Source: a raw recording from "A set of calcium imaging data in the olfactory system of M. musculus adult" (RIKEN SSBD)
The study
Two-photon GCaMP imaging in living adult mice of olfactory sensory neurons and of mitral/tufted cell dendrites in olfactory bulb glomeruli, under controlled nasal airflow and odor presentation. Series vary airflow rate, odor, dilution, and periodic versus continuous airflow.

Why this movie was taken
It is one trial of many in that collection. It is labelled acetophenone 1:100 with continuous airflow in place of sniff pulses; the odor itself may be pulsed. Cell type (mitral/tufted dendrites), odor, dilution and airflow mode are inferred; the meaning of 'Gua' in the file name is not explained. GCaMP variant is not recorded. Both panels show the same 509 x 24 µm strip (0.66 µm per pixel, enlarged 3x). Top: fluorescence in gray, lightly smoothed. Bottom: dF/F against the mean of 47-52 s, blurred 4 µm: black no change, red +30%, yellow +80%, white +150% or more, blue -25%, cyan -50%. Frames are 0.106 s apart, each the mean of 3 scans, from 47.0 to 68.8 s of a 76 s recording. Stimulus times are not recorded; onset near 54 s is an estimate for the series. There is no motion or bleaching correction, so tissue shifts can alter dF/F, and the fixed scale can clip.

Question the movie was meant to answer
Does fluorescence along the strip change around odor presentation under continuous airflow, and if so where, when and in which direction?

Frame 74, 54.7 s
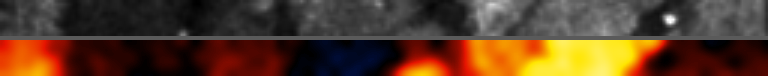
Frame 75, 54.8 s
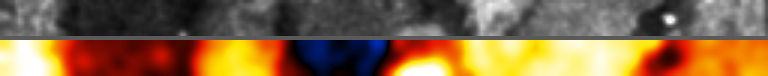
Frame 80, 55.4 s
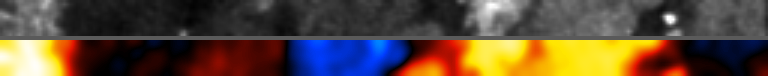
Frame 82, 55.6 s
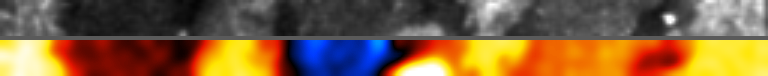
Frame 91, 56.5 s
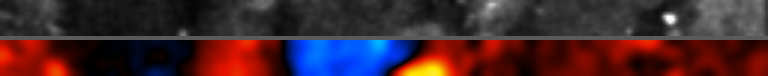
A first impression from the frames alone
Odor drives a regular train of ten volleys at about 1.6 Hz under nominally continuous airflow. Frames: volleys recur about every 0.6 s from 54.9 to 60.4 s and are absent before and after. The tissue sways at the same frequency throughout, yet the strongest repeaters do not pulse with it outside the response. Established: inhalation normally patterns olfactory input, and continuous flow is meant to reduce this. Inference: a residual breathing or flow cycle gates odor access, odor makes a subthreshold mechanical or centrifugal rhythm effective, or the odor itself was pulsed. The frames cannot choose among these.

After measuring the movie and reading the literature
Ten regular volleys, probably imposed by odor pulses
In this one recording, some of the imaged regions of a mouse's smell centre brightened ten times during odor, about 0.6 seconds apart; a beat this even most likely comes from the machine pulsing the odor, but no stimulus log or second recording was available to test that.

The tests that would decide the cause (valve log, nasal flow, respiration, repeat trials) could not be run, and the proposed refutation, drift of volleys against tissue sway within the train, came out undecided. What follows is one trial.

The movie is a strip of mouse olfactory bulb, presumed mitral/tufted dendrites, during what is labelled acetophenone in continuous airflow. The first reader saw about ten volleys. They are there, in 5 of 8 measured tuft areas: four rise two- to five-fold ten times between 54.7 and 60.8 s, and the central tuft pulses weakly on top of suppression. Three others give one large response that decays below baseline. In three of the four strong repeaters the rhythm outside odor is at most 1.3% of that during it; the dim stretch keeps a weak, out-of-phase 7% afterwards. Sway of about 0.1 µm cannot make such changes, and three-scan averaging would strongly weaken a faster aliased rhythm.

The volleys are regular. Leaving out the first, which is early in 4 of 5 areas, periods are 0.597-0.601 s in four areas and 0.608 s in the fifth. Scatter is 4 ms in the cleanest tuft and 9-19 ms elsewhere; simulation shows 4 ms is the measurement floor and makes 10 ms of true jitter unlikely there. With the first volley kept, scatter is 17-40 ms.

The reader wrote that tissue sways at the same frequency throughout. Sway, presumably breathing, is 1.62 Hz before and after odor, with confidence intervals that exclude the volleys' joint 1.66 Hz, and it slides against a 0.6 s clock. So the volleys do not run at the resting sway rate. Whether it changed during odor is unknown: estimates there look locked, but injected locked and free-running sways could not be told apart.

The best explanation is odor delivered in about ten 0.6 s cycles in a steady carrier flow. The record allows pulsed odor, and in rats continuous flow gave only a tonic odor response and no slow field rhythm. I give an external clock about 80%, odor pulsing 68%, breathing 14%. The 0.608 s area, the long first interval and the locked-looking sway count against certainty.

The source paper, probably Iwata, Kiyonari and Imai 2017 by inference, could not be read. Mitral/tufted cells following pulsed odor in steady flow is already in print (PMC9145232). What is seen is the train and its timing; its cause is untested. If the odor was pulsed, nothing new in principle remains.

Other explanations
1. Breathing gates odor access, about 14%. FOR: frequency within 3%; sway during odor reads about 1.67 Hz jointly and its phase relative to volleys is nearly constant within odor; pre and post sway do not join as one 1.62 Hz rhythm, so breathing may have sped up. AGAINST: resting sway is slower; sway phase extrapolates to 0.04 at the first volley and about 0.3 at the last; low jitter. CONTROL: sway injected at 1.618 or 1.668 Hz at about the natural size gave overlapping total phase drifts (-0.03 to -0.46 against -0.03 to +0.11 cycle), so sway inside the odor window decides nothing. 
2. Residual or mislabelled pulsed airflow, about 12%. Same clock; the continuous label is itself inferred. AGAINST: no rhythm before odor, but quiet tufts may not report weak mechanical drive. 
3. Intrinsic or centrifugal rhythm unmasked by odor, about 5%. FOR: selective tufts with lags of 28-80 ms. AGAINST: regularity, abrupt end, no rhythm before. 
4. Motion, aliasing or display, about 1%. Sway is ~0.1 µm against two- to five-fold changes. Averaging 3 scans passes only 14-20% of a signal near 7.8 or 11 Hz, so aliasing is unlikely for the large volleys. It is possible for the tiny sway, which could be aliased heartbeat; calling it breathing is inference.

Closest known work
Nearest: PMC9145232 (opened, passages read). Mouse M/T cells couple to valve-driven odor pulses (2 and 20 Hz) with total airflow held about constant by an anti-correlated blank valve. Same: M/T following of pulsed odor in steady flow. Differs: electrophysiology, breathing mice, other odors. Left as new if odor was pulsed: nothing in principle, only one more example in glomerular GCaMP. 
PMC8127944 (opened, passages): glomerular M/T GCaMP follows odor plumes, strongest responders best; wide-field, awake. 
PMC3398873 (opened, passages): rat, dye imaging; continuous flow evokes only a tonic component, pulsed flow adds a phase-locked one. 
PMC3027679 (opened, passages): rat, continuous flow gives no slow LFP rhythm. 
PMC12506969 (opened, passages): summarises Iwata 2017. 
PMC7378796 (opened, passages): sniff-locked GCaMP6f in M/T cells and sensory input. 
PMC6597857 (opened, passages): artificial inhalation and M/T GCaMP, including suppression.

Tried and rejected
Global registration failed on a library argument; replaced by spot centroid and gradient sway. Centroid within odor is biased by neighbouring brightening. Gradient sway with response components recovers an injected 1.55 Hz sway of 0.13 µm, but at natural size it cannot tell locked from free-running sway in the odor window. A single coherent sway across pre and post failed: two nearly equal solutions near 1.59 and 1.65 Hz. A continuing rhythm after odor in the dim stretch was judged weak and out of phase. Withdrawn from my first draft: 'exactly 0.600 s' and '3.7 ms jitter' as a property of the train; they held in one ROI after dropping the first volley, and frame timing is not known that well.

